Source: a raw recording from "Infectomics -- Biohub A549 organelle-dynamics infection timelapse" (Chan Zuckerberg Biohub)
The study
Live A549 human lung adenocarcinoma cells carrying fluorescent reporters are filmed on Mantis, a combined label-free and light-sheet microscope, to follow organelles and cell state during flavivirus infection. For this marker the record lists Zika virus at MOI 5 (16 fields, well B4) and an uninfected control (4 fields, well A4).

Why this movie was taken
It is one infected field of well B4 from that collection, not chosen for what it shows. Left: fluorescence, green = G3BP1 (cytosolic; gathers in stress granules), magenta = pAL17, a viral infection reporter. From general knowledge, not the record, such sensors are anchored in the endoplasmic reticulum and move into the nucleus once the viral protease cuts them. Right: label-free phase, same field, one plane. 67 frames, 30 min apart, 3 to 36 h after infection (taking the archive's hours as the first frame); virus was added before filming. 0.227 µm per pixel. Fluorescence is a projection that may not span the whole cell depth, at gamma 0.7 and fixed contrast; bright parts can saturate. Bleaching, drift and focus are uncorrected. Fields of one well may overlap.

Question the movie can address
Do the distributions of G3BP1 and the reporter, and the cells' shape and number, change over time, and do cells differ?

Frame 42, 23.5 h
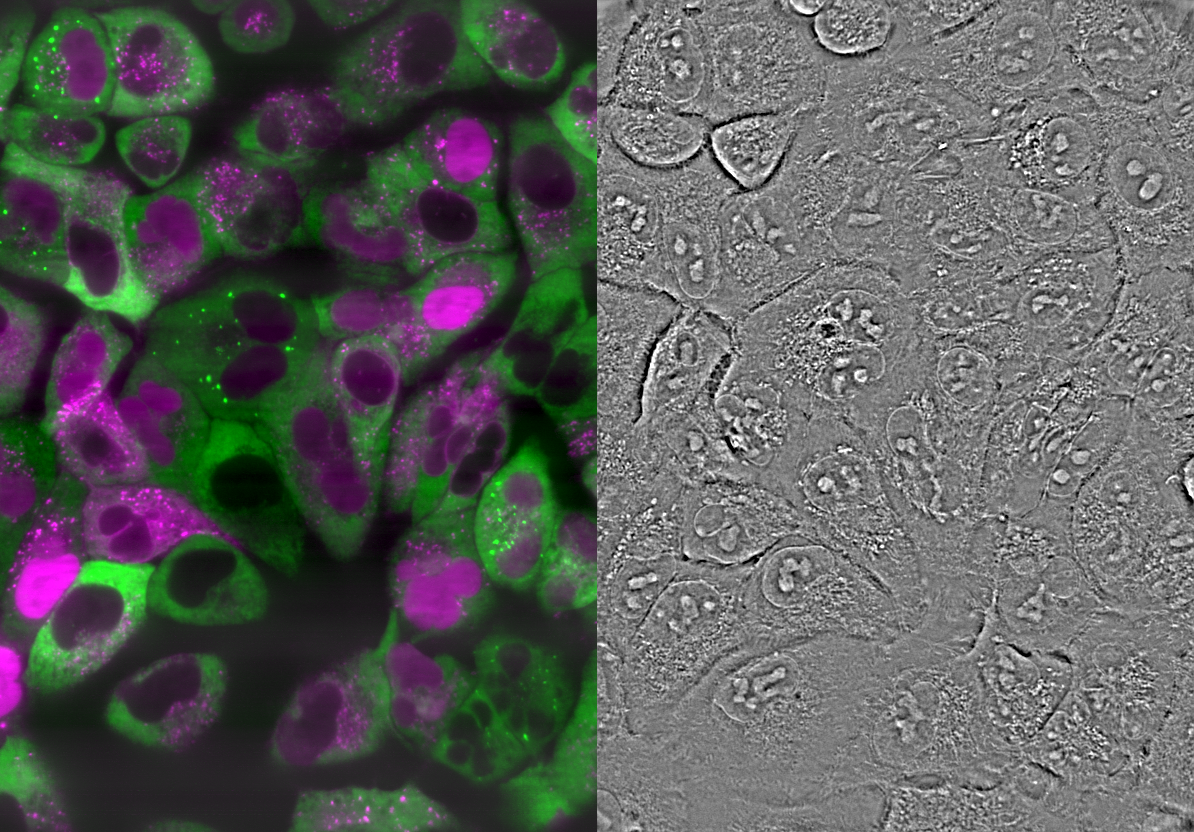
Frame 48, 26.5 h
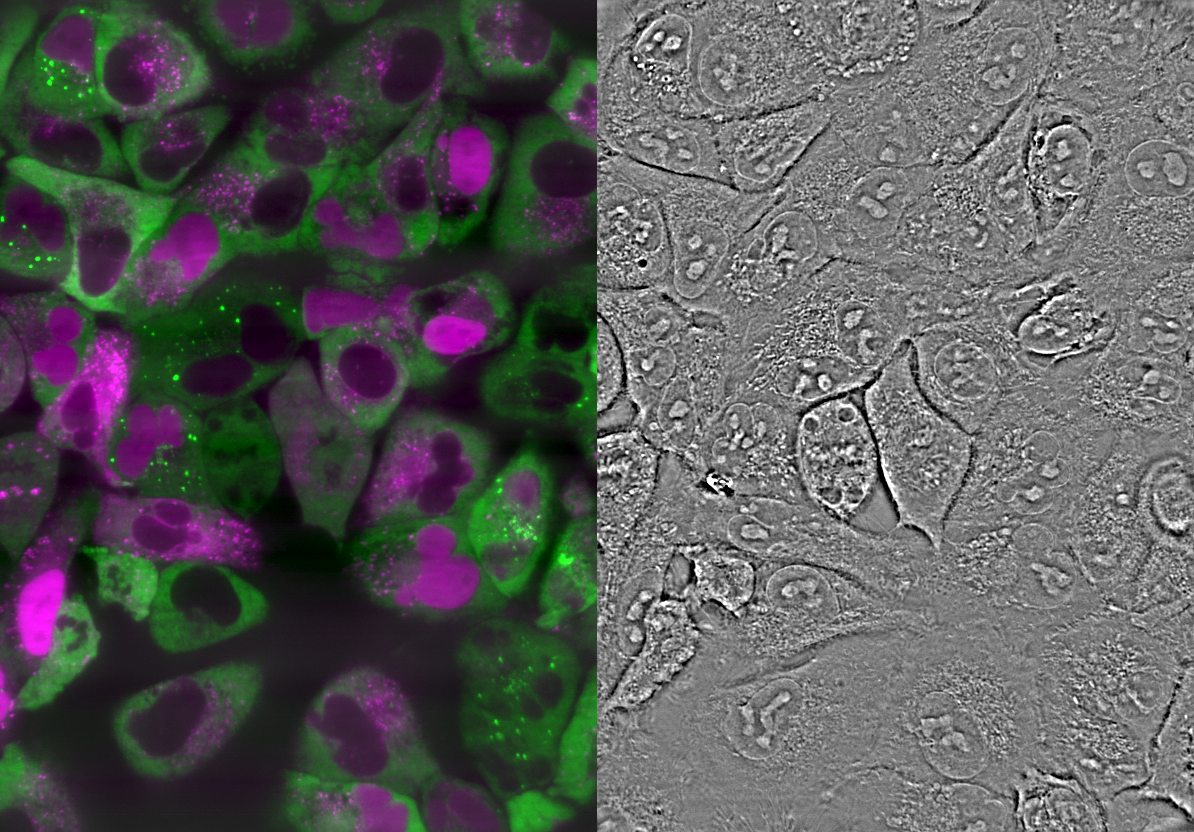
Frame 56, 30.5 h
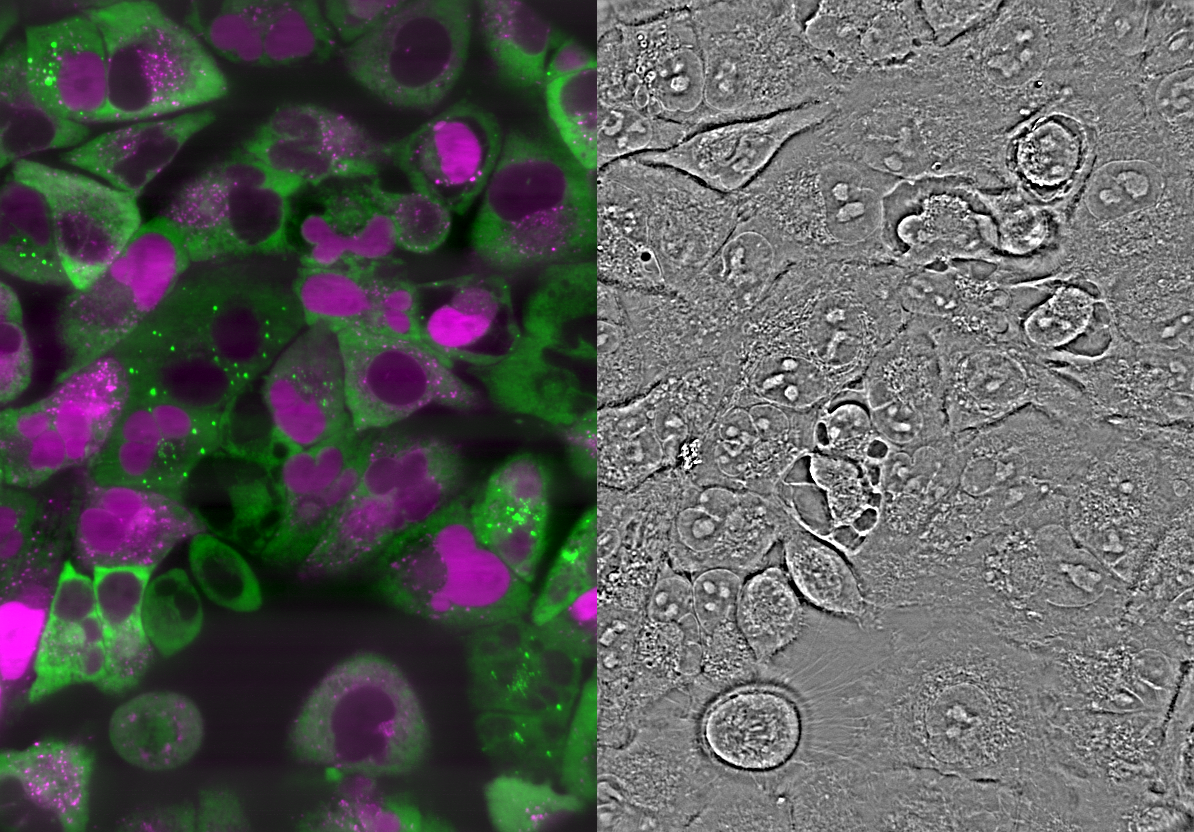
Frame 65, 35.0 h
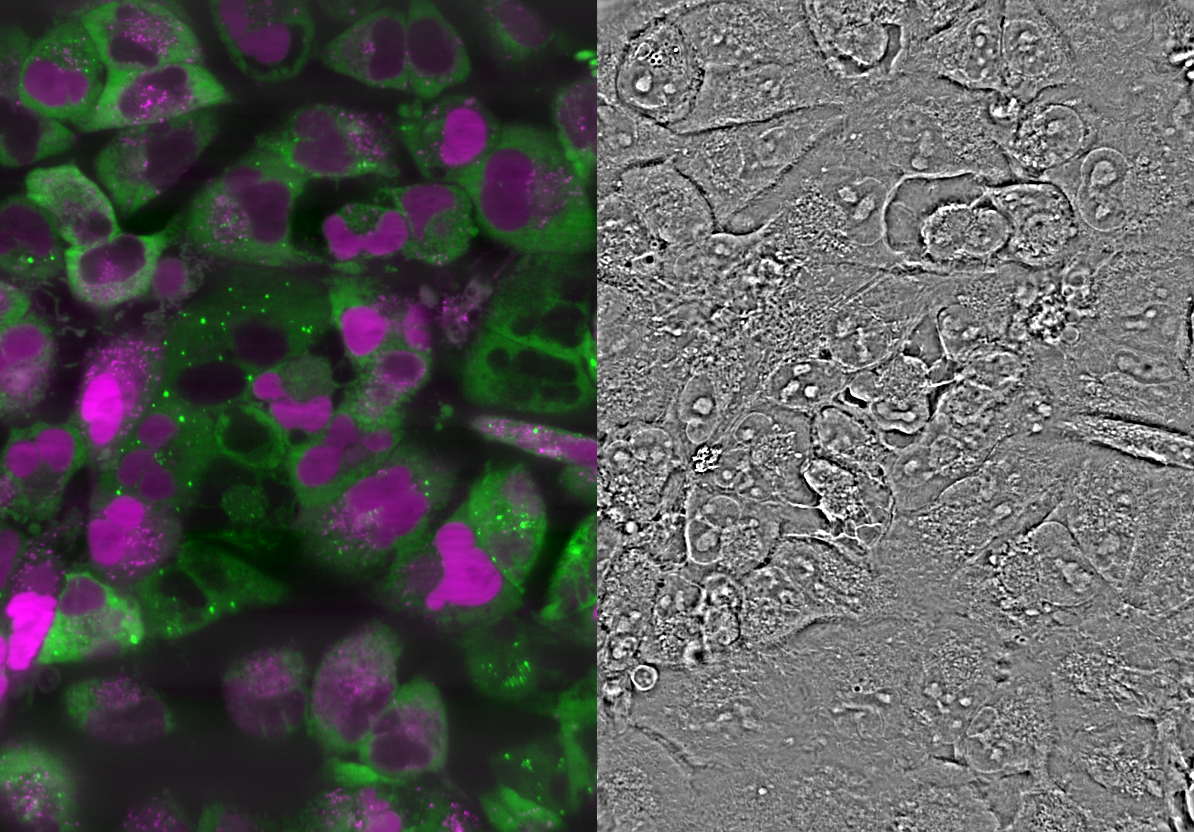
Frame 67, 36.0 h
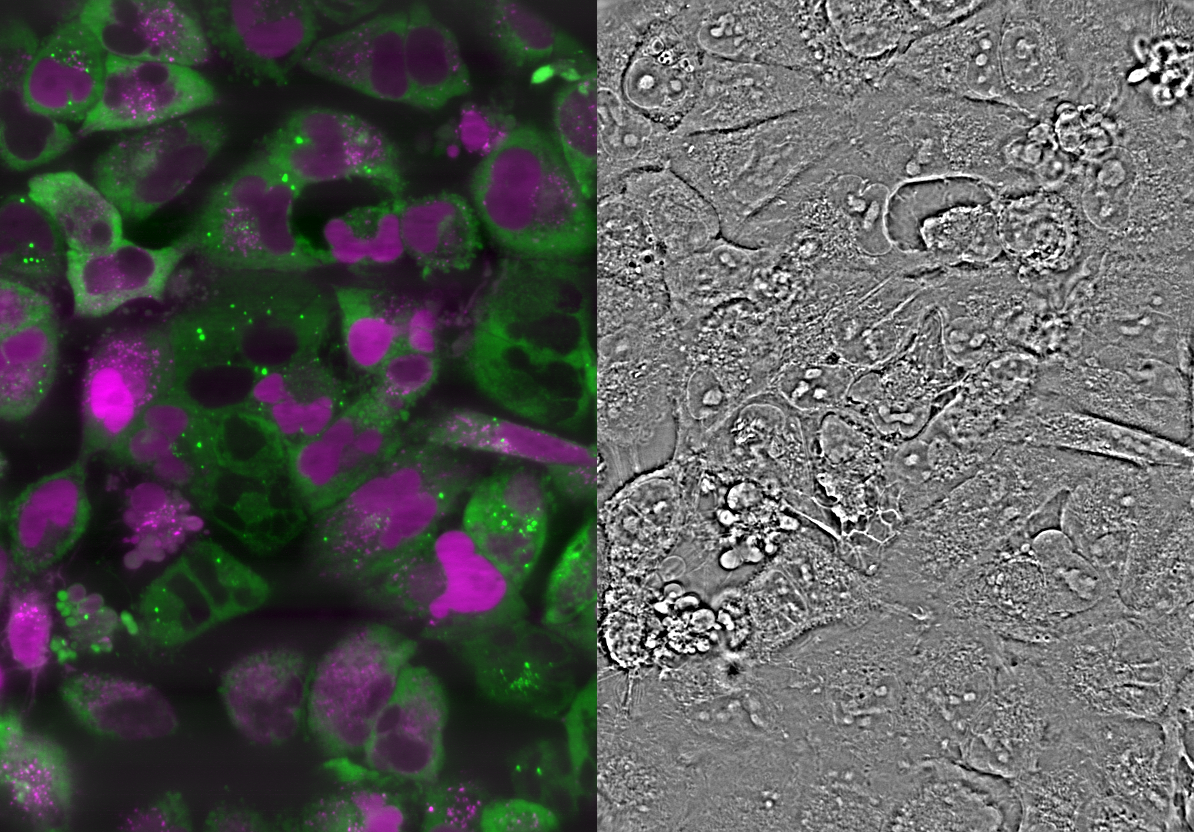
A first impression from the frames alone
G3BP1 forms a beaded ring or arc beside a reporter-filled nucleus. G3BP1 spots below this nucleus form an arc at about 27.5-28 h and a small ring with a darker centre at about 30-34 h, while the cell's other granules stay scattered. This is not the usual random cytoplasmic distribution of stress granules. The ring lasts for hours, so chance alignment is less likely. I infer that G3BP1 condensates dock around an organelle cluster, the centrosome region or a replication compartment. G3BP1 is reported to associate with Zika RNA, so it could be recruited by the virus rather than by translational arrest alone.

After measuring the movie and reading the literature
G3BP1 beads cluster, sometimes ring-like, beside infected nucleus
Late in Zika infection, small clumps of the RNA-binding protein G3BP1 gather in a pocket beside the nucleus of some cells, and in one cell they were arranged as a hollow ring in some frames, although the hollow shape passed an unbiased test in only 5 of 17 frames.

The decisive tests of what lies inside this structure (viral RNA or protein, ER, Golgi and centrosome labels, raw z-planes) cannot be run on this movie, and the shape test that could be run was only partly favourable. With a centre not chosen to favour a ring, the beads are hollower than a filled disc in 5 of 17 frames in the main cell, and in 0 of 11 measurements of other cells.

G3BP1 is normally spread through the cytoplasm and condenses into granules when translation stops. In this Zika-infected A549 cell, whose lobed nucleus holds the cut reporter, large granules scatter, but fine beads gather in the nuclear notch from 24.5 h. By eye they form an arc, then an almost closed ring of 3-4 µm at about 28.5-31 h, then a clump. The cluster lasts to about frame 66; the ring is intermittent. My first measurement, an empty core in every frame 50-62, used centres picked for ring shape and cannot serve as proof. Against beads scattered over the cell, the ring score beat the null maximum in 4 of 13 frames.

What repeats is the cluster, not the ring. Bead groups beside the nucleus appear in 4 of 5 infected movies on close inspection, and about 7 of 11 detector hits shown were genuine by eye; the single control opened gave none but one cell edge. One cell in field B_4_002002 looks ringed, and a smooth round body with G3BP1 and some reporter precedes its beads, but its ring did not pass (p 0.08-0.41). In another field the pale round body lies beside the beads, not within them. All infected fields share one well, so association with infection rests on one well against one control movie.

The projection collapses depth, so an unhollowed cluster at mixed depths could look like a ring in some frames; frames 54 and 55 (p below 0.01) argue against this being the whole story. The gamma display and saturation do not create beads, and the reporter shows no matching dots.

The leading reading, at 0.42, is condensates around a juxtanuclear inclusion such as a replication compartment. This is inference. PMC6613768, the nearest paper opened, reports G3BP1 with dsRNA in fixed Huh7 cells. PMC10830107 reports no enrichment in replication organelles, and the compartments in PMC10754076 are larger. Ordinary granules crowding the centrosome or Golgi pocket is nearly as likely, at 0.33.

The record has no paper. Left as new is only the live time course of a juxtanuclear bead cluster, with an occasional hollow shape in one cell.

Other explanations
1. Ordinary stress granules or RNase L bodies crowding into the centrosome/Golgi pocket, with no specific docking; infection only supplies the stress. 0.33. For: 0 of 7 tested clusters in other cells were hollow, and scattered granules accompany the clusters. Against: ring beads look finer than the large granules by eye.

2. Beads on a lysosome, lipid-droplet, autophagic or vacuolar body. 0.12. For: HCV shows G3BP1 in lipid-droplet rings (PMC13387004, abstract only). Against: no clear lumen in phase, by eye.

3. The ring outline is a chance or projection view of an unhollowed cluster at mixed depths. 0.12. For: 12 of 17 frames do not differ from a filled disc, and depth is collapsed. Against: p below 0.01 in frames 54 and 55, and adjacent frames 48-49 agree.

4. Diffuse cytoplasm squeezed round a vacuole, or reporter crosstalk. 0.01. Against: discrete beads without matching magenta, and low diffuse G3BP1 around them.

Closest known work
Nearest opened: PMC6613768 (passages around Fig. 5-6; figures not viewed). Fixed Huh7 cells, ZIKV MOI 5, one day: G3BP1 colocalises strongly with dsRNA, partly with NS5 and with envelope, and co-purifies with replication complexes. Same: virus, MOI, G3BP1 at viral sites. Differs: fixed, other cell line, and no beaded cluster, ring or time course in the text read. Left as new: only the live time course of a juxtanuclear bead cluster and its occasional hollow shape in one cell.

PMC10830107 (opened): fixed A549 RNase L-knockout cells at 24 h; 10% of ZIKV-infected cells have granules, viral RNA is depleted from them, and G3BP1 is not enriched in replication organelles. A hollow core could fit exclusion, but no ring is described in the text read.

PMC10754076 (opened, passages): live ZIKV perinuclear ER compartments, 50-300 µm²; no G3BP1 in the passages read.

PMC5531678 (opened, passages): ZIKV concentrates TIAR in perinuclear foci with viral RNA and NS1; it cites perinuclear sequestration of G3BP1 by JEV capsid/Caprin-1.

PMC13387004 (abstract only): G3BP1 in lipid-droplet-associated rings in HCV infection; the closest shape.

PMC5066959 (abstract only): rabies stress granules closely connected to viral factories.

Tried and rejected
A first bead detector gave similar counts in infected and control movies because mottled bright cytoplasm passed; it was replaced by one needing local contrast and no magenta match. That one still catches edges and blobs, and gives 0-1 hits in early infected frames, so its counts are upper limits.

The ring tracker picks centres that maximise the ring score, so its empty cores are circular; a check replaced it as the test, and weakened the claim. The tracker also lost the main cell at frames 44-47 and scored the field_B_4_002002 ring convincingly at frame 52 only. A stricter script printed nothing.

Ring-averaged phase gave no consistent core. Pale-body intensities in a check are contaminated by the nucleus and background and are not used; at frame 44 in field_B_4_002002 the sampled body was no brighter than nearby cytoplasm, probably off-centre. The idea that ring beads are dimmer than outside beads failed by median contrast (inside exceeded outside in 12 of 13 frames), although weak background peaks dominate outside. A reporter-filled micronucleus is unlikely, as the core has no raised reporter.

